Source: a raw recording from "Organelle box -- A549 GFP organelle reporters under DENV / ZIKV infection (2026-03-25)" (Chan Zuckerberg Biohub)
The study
Live A549 human lung adenocarcinoma cells, each well carrying one GFP-tagged organelle marker, were imaged in 3D every 6 h on a spinning-disk confocal under four conditions: two uninfected replicate wells, Dengue virus and Zika virus. With this marker there are 9 Dengue fields, 9 Zika fields and 16 uninfected fields.

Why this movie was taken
It is one field of an uninfected control well (B2), part of a systematic collection and not chosen for what it shows. Left: GFP-tagged H2BC21, a chromatin marker, as the archive's maximum projection, which may not span the cells' whole depth; shown reduced in size at gamma 0.7 with fixed contrast, and the brightest parts can saturate. Right: label-free phase of the same field, one plane, reconstructed from brightfield. Scale 0.353 µm per pixel. Only 4 frames, at 0, 6, 12 and 18 h after the first; cells can move, divide or detach unseen between them. No correction for bleaching, drift or focus was added. Fields of one well may overlap and are not independent replicates.
Question the movie was meant to answer (inferred; the record states none): without virus, what do the chromatin signal and the cells' number, shape and arrangement look like over 18 h, as a baseline for the infected wells?

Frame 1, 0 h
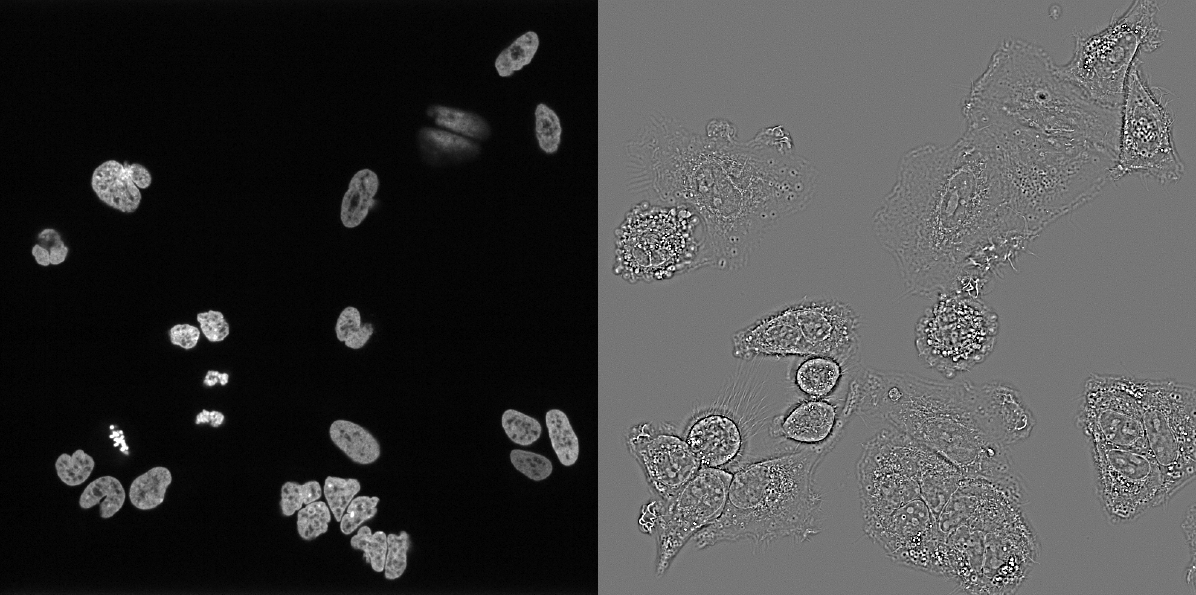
These are A549 lung epithelial cancer cells growing as small islands with open substrate between them. Their chromatin is reported by GFP-tagged H2BC21, a histone H2B that is built into nucleosomes with H2A, H3 and H4, so the signal follows DNA packing: diffuse in interphase, concentrated when chromosomes condense. Without virus, the cells should cycle and fill the gaps; this well sets the baseline for judging nuclear change or cell loss in the Dengue and Zika wells.

The population is proliferating. Most cells are in interphase, with finely textured chromatin around dark gaps, the larger ones probably nucleoli that hold little H2B. In the lower-left island, one cell is in metaphase: its chromosomes form a dense plate seen edge-on, and its body has rounded up, leaving thin retraction fibres on the substrate. Beside it, a cell has just segregated its chromosomes into two compact masses, each now in its own rounded daughter, so it is in telophase or cytokinesis. The neighbouring pair of small, bright nuclei probably comes from a slightly earlier division, although a binucleate cell is possible.

Several nuclei are lobed or notched, a common irregularity in cancer lines. Two rounded, heavily granular cells may be stressed, but their chromatin is neither collapsed nor fragmented.

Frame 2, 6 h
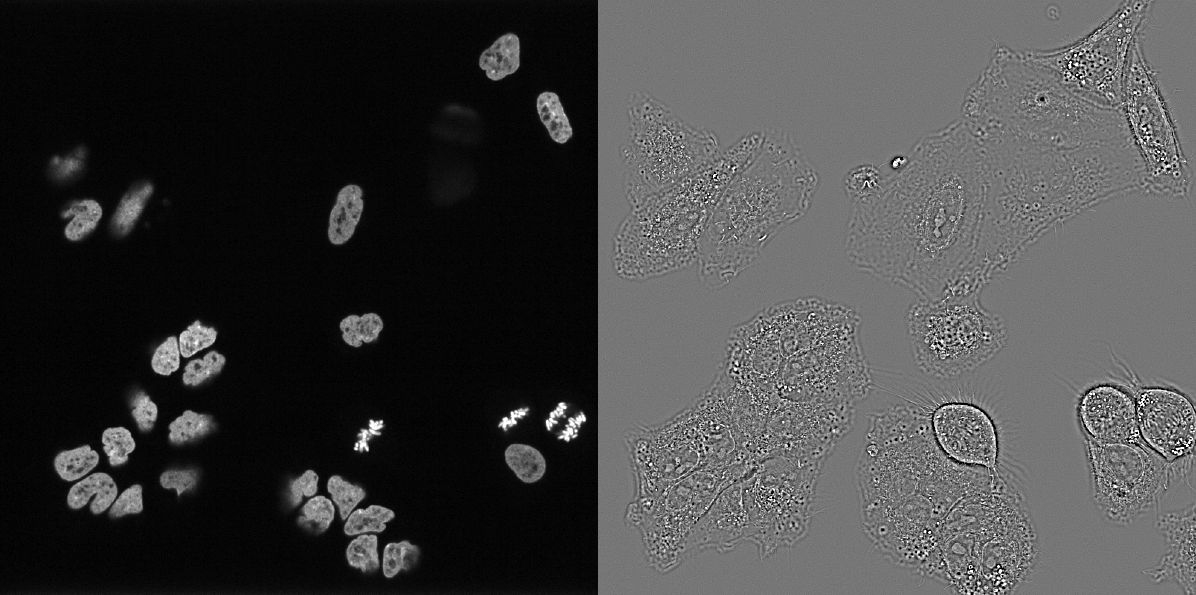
Without virus, the cells keep cycling, and the divisions caught earlier have run to completion. The metaphase plate and the telophase masses in the lower-left island are gone. In their place are interphase nuclei, so the chromosomes have decondensed, nuclei have re-formed and the daughters have flattened into a continuous sheet. Ten nuclei stand where there were eight chromatin masses. The metaphase cell explains one of the extra two; the other needs a further division, an arriving cell or a nucleus newly within the projected depth. Individual lineages cannot be traced across 6 h.

New cells have entered mitosis. In the right-hand island, two of three cells have rounded up: one carries a single condensed plate, while its neighbour's chromosomes lie in two parallel sets about 8 µm apart with a clear gap between them, as in anaphase. They may be sister cells still in near synchrony. A third rounded cell, anchored by retraction fibres, is in prometaphase or metaphase.

The granular cell near the centre has partly respread, and the upper-left one has given way to flat cells, weakening the stress reading. That upper-left island now holds three nuclei instead of two, from division or immigration, and two tiny faint chromatin bodies lie beside one of them. The two upper nuclei have faded and blurred, probably by leaving the projected depth, since the cytoplasm there remains spread.

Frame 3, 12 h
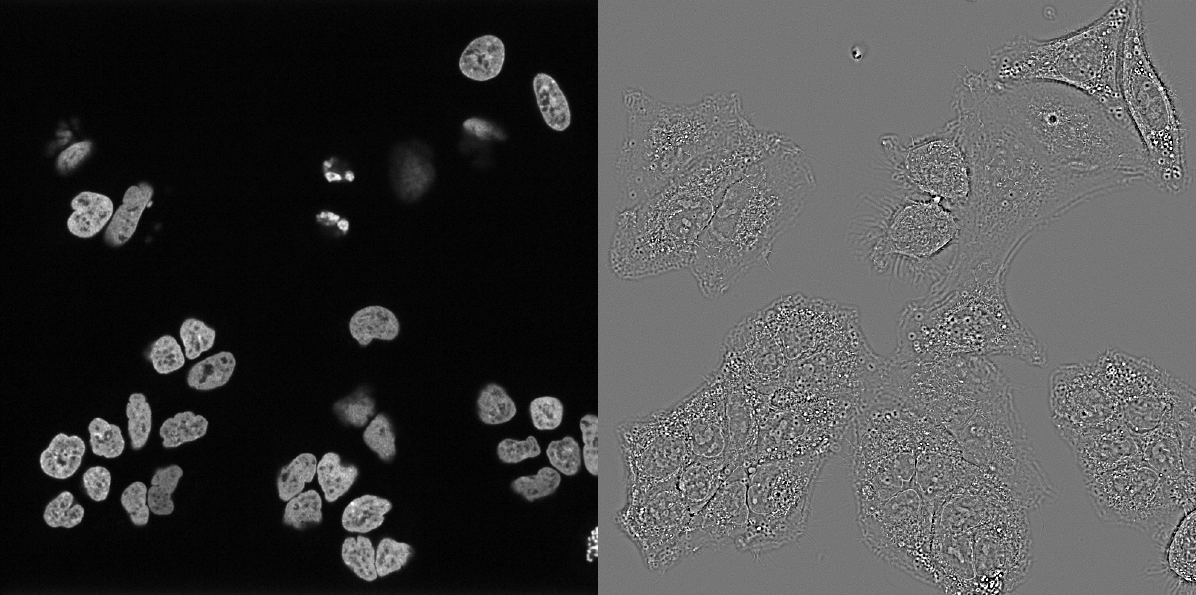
Without infection, the population keeps converting mitoses into interphase cells. In the right-hand island, the plate-stage cell, its anaphase neighbour and the interphase cell have given way to five clustered interphase nuclei, the count expected if both divisions succeeded. A sixth nucleus lies at the field's edge. The plate in the rounded central cell has gone too. Two nuclei lie nearby, probably its daughters, and the cells there have flattened to join neighbouring islands.

The large spread cell in the upper middle has now probably divided: in its place, two adjoining rounded cells meet at a bright point that may be the midbody. Each holds a compact chromatin group, roughly 18 µm from the other and broken into a main mass with one or more smaller lumps. This fits telophase or late cytokinesis, with H2B still densely packed; the lumps may be one curved mass sampled incompletely in depth, or chromosomes left apart from the rest. Another rounded cell, at the lower-right edge, has condensed chromosomes.

The lower-left island shows about eleven nuclei rather than ten, from another division or a nucleus newly within the projected depth. One formerly faint upper nucleus is clearer, supporting the depth explanation. In the upper-left island, several small chromatin bodies now lie beside the uppermost nucleus, and faint ones persist beside the elongated nucleus; they may be micronuclei. No clear death is visible among the attached cells.

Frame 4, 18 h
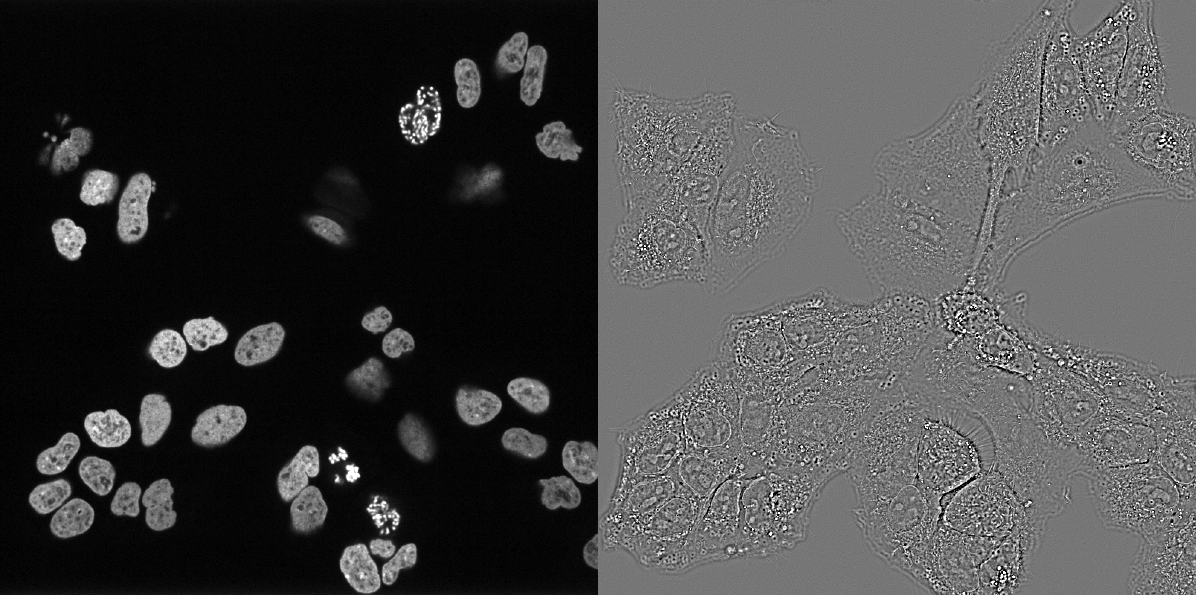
Uninfected cells keep dividing and spreading, and the lower islands have joined into a nearly continuous sheet. Some divisions probably fell entirely between frames: compact nuclear pairs now replace the single central nucleus and the notched nucleus in the upper-left island. In the upper-right island, extra interphase nuclei could come from division or immigration.

New mitoses show different stages. One upper-right nucleus holds many separate condensed chromatin patches within a nuclear-shaped outline while its cell stays flat, which fits prophase. In the lower-middle island, two cells have partly rounded, one with a prometaphase-like chromosome cluster. The other's chromatin lies in two larger clumps and a small one; its retraction fibres favour mitosis over apoptosis, but a multipolar spindle, lagging chromosomes or incomplete depth sampling is possible.

The two telophase cells have given way to flat cytoplasm with one clear nucleus and a broad faint one. The faint one could be the second daughter's or the nucleus of the spread neighbour, which was already faint, so at least one nucleus expected here is hidden or has moved and the outcome of the division is unknown. The lower-left island has about twelve nuclei. Two of them, near its centre, look larger by roughly a fifth to two-fifths, and smoother, from interphase growth, flattening or a change in the depth sampled. Small chromatin bodies persist beside two upper-left nuclei. The baseline is proliferation without obvious cell loss.

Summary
A549 cells cycle between a flat interphase state, with H2B in loosely packed chromatin around darker gaps, and a rounded mitotic state, with H2B concentrated in condensed chromosomes. Cell division followed by respreading builds the sheet. At 0 h the cells formed separate islands, with one cell in metaphase and another in telophase or cytokinesis. By 6 h those figures had given way to interphase nuclei, three other cells had entered mitosis, one in anaphase, and the upper-left island had gone from two nuclei to three. By 12 h the right-hand island had gone from three cells to about five interphase nuclei, and a spread upper-middle cell had probably divided. By 18 h the lower islands had nearly merged, one nucleus looked prophase-like, and two neighbouring cells were partly rounded with condensed chromosomes. Visible chromatin bodies, leaving out the tiny ones, rose from about 26 to about 43, and the cells spread from about half to about two-thirds of the field. Division explains much of the rise, but migration and nuclei entering the projected depth also contribute. Individual lineages remain inferred across the 6 h gaps.

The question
The movie answers this partly. Uninfected nuclei are mostly oval, lobed or notched, with fine chromatin texture, and every frame of this field contains two or three mitotic events. Rounding in mitosis is followed by flat interphase cells (0 to 6 h and 6 to 12 h), and islands grow and join (12 and 18 h). No attached cell clearly dies. Rounding, bright compact chromatin or irregular nuclei therefore cannot by themselves be taken as viral damage. Two other uninfected fields, one from each well, also show lobed nuclei and growing islands, but each has a frame with no clear mitosis, so the steady mitotic count here is not a norm; a Dengue field also contains mitoses, so their presence does not separate the conditions. Dim nuclei in well-spread cells, seen in all frames, make absolute GFP intensity an unreliable baseline. One field sampled four times cannot give division rates, rare death rates or well-to-well variation; the full set of uninfected fields is needed.

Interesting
1. Small chromatin bodies appear in the upper-left island after 0 h: beside the elongated nucleus at 6, 12 and 18 h, and beside the uppermost nucleus at 12 and 18 h. The first were seen once the island had gone from two nuclei to three, so one faulty division could have left micronuclei in both daughters. Ruptured micronuclei can be recognised by cGAS [PMC9894866], so they would be a baseline source of DNA sensing; the bodies could instead be nuclear lobes cut by the projection or debris. Confidence is moderate that they exist, low on their origin. Full-depth stacks with lamin, centromere and cGAS staining would test this.

2. Chromosome segregation may sometimes go wrong. The 18 h cell with three chromatin clumps could have a multipolar spindle or lagging chromosomes, and each chromatin group of the 12 h telophase pair is broken into a main mass and smaller lumps. Incomplete depth sampling could give both pictures. The nuclei visible at 18 h do not show how the telophase pair ended, because one nucleus expected there is missing and a faint neighbour lies close by. Confidence is low. Imaging full depth every few minutes with tubulin and membrane markers would decide.

3. Neighbours enter mitosis together in the right-hand island at 6 h and the lower-middle island at 18 h. They may be sisters inheriting similar cycle timing, as cycle lengths are correlated between related cells in other human cancer lines [PMC7018508], or this may be chance. Confidence is low. Lineage tracking with a FUCCI reporter, compared with randomised neighbours, would separate these.

